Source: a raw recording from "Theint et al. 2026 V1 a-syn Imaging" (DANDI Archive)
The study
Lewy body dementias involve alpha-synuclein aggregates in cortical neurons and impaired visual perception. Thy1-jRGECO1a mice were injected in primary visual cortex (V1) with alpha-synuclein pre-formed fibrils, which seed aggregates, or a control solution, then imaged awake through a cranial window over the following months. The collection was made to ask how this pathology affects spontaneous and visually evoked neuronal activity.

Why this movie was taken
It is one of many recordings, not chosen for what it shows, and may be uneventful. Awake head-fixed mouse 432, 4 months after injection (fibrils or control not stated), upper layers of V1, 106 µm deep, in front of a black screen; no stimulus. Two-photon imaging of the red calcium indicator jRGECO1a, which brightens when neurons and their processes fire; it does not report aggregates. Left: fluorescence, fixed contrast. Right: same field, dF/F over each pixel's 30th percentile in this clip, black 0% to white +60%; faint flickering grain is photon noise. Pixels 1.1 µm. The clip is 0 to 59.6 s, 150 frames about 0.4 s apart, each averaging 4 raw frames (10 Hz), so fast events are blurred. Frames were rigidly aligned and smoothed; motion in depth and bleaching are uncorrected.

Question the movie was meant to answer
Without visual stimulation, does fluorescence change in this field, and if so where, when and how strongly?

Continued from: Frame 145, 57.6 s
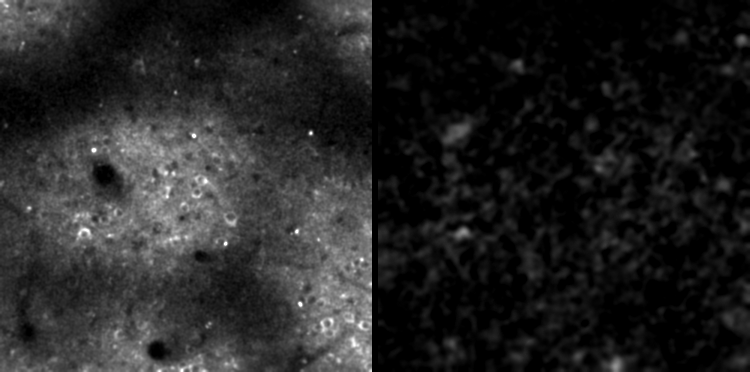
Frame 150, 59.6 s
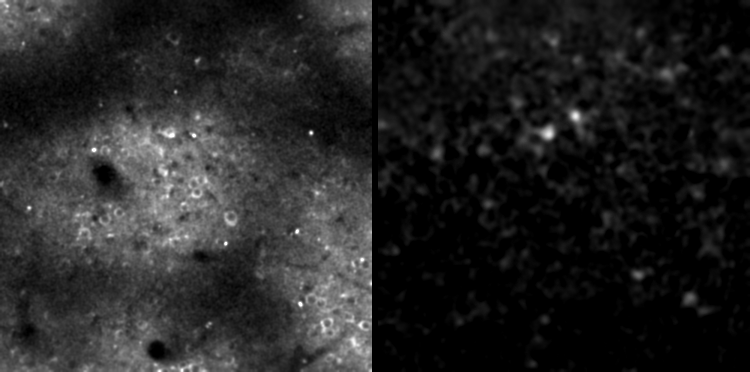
V1 ends the clip as it began, with sparse turns of firing in a few neurons. At 58.0 s a soma high in the vessel shadow, rising since 57.6 s, peaks and is nearly gone 0.4 s later. At 58.8 s one toward the upper right brightens, its ring emerging in raw fluorescence, and is still raised at 59.2 s. A soma at the central cluster's upper margin then brightens strongly at 59.2 s and stays bright at 59.6 s, clearly in raw fluorescence too, so a spike burst is likely. A neighbour joins it 0.4 s later, while the upper cell of the lower-right pair, active at 59.2 s, is already fading, as clearing calcium would.

The neuropil is near its floor at 58.4 s, returns weakly, and finally persists mainly in the upper field. Meanwhile the large right-hand arc becomes a full ring and one upper ring replaces another, so the tissue has moved in depth over about two seconds. That probably explains the upper-field haze and makes brief signals from upper cells less secure.

Across the minute, spontaneous activity was real but brief and scattered. More somata were raised during the field-wide neuropil rises than between them, which points to shared input, although movement was not measured independently.

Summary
Excitatory neurons in upper V1 receive recurrent, thalamic and arousal-related input. When they spike, calcium enters and jRGECO1a brightens until the calcium is cleared, with a half-decay of only 110-180 ms in this type of mouse (PMC6181368). With only a black screen, this network fired sparsely, with single somata or a handful taking brief turns. A soma in the upper vessel shadow fired at 4.4 to 4.8 s and two left-edge cells together at 6.8 s. A lower-margin soma of the central cluster jumped at 11.6 s and again at 16.8 to 17.2 s. Two lower-right cells about 30 µm apart were active together from 20.8 to 22.4 s. Activity waned around 30 to 35 s, before the large ring-shaped soma right of the cluster fired repeatedly from 36.0 to 38.4 s. Two cells about 340 µm apart fired at 41.6 to 42.0 s. Most cells were quiet from 52.8 to 56.0 s, and scattered responses resumed until 59.6 s.

The neuropil also rose and fell across the field, often within one frame. Slow movement in depth changed the upper rings over several seconds and explains much of the upper-left haze, but it matched the field-wide rises poorly. Somata were raised more often during those rises, although never more than about a tenth of the cells at once, so I saw no population-wide burst.

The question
Answered for this clip. Fluorescence clearly changes without stimulation. The secure changes are in scattered single somata, lasting from under half a second to about three seconds and reaching at least +60%, the top of the scale. The best evidence is at 4.4 to 4.8, 6.8, 11.6 to 12.0, 16.8 to 17.2, 21.2 to 21.6, 36.0 to 38.4, 41.6 to 42.0, 46.4 and 56.4 to 56.8 s, when cell bodies also brightened in raw fluorescence. Field-wide rises (10.4, 11.2, 16.0, 16.8, 20.0, 38.4, 40.8 s) are weaker, about 7 to 12%. They probably reflect shared activity in dendrites and axons, because compact bright dots do not follow them as they would a change in illumination, and because more somata are active with them. Movement was not recorded, so it cannot be fully excluded. Steady firing would be hidden in the baseline. One clip of unstated treatment says nothing about fibrils.

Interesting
1. The lower-right pair was active together at 20.8 to 22.4 s and modestly around 24.0 s, but the upper cell fired with its partner faint at 51.2 s, and the lower cell alone at 41.6 to 42.0 s. They may share input without being tightly coupled. Confidence is low, with so few events. Compare their correlation in long, neuropil-corrected recordings with other pairs at similar distance, then stimulate one optically.

2. A few cells recur. The lower-margin soma, a left-edge soma and the lower-right pair each fired in several separate bouts, and the lower-right soma's brightness at 0.0 and 21.6 s was largely activity, since it is a more ordinary ring at 16.4 and 40.8 s. They may belong to a recurrently active minority. Confidence is moderate for repeated activity, low for a stable minority. Track the same cells across days.

3. The number of raised somata follows the neuropil signal (correlation about 0.56 after subtracting local haze, against at most 0.17 when one is shifted in time), and the link also appears in another recording from this mouse at 200 µm and in one from another mouse. Neuropil may report a shared drive that lets a few cells reach threshold. Confidence is moderate, because mouse movement could drive arousal and displace tissue together. Combine a calcium-insensitive marker with volumetric imaging, pupil and locomotion tracking.

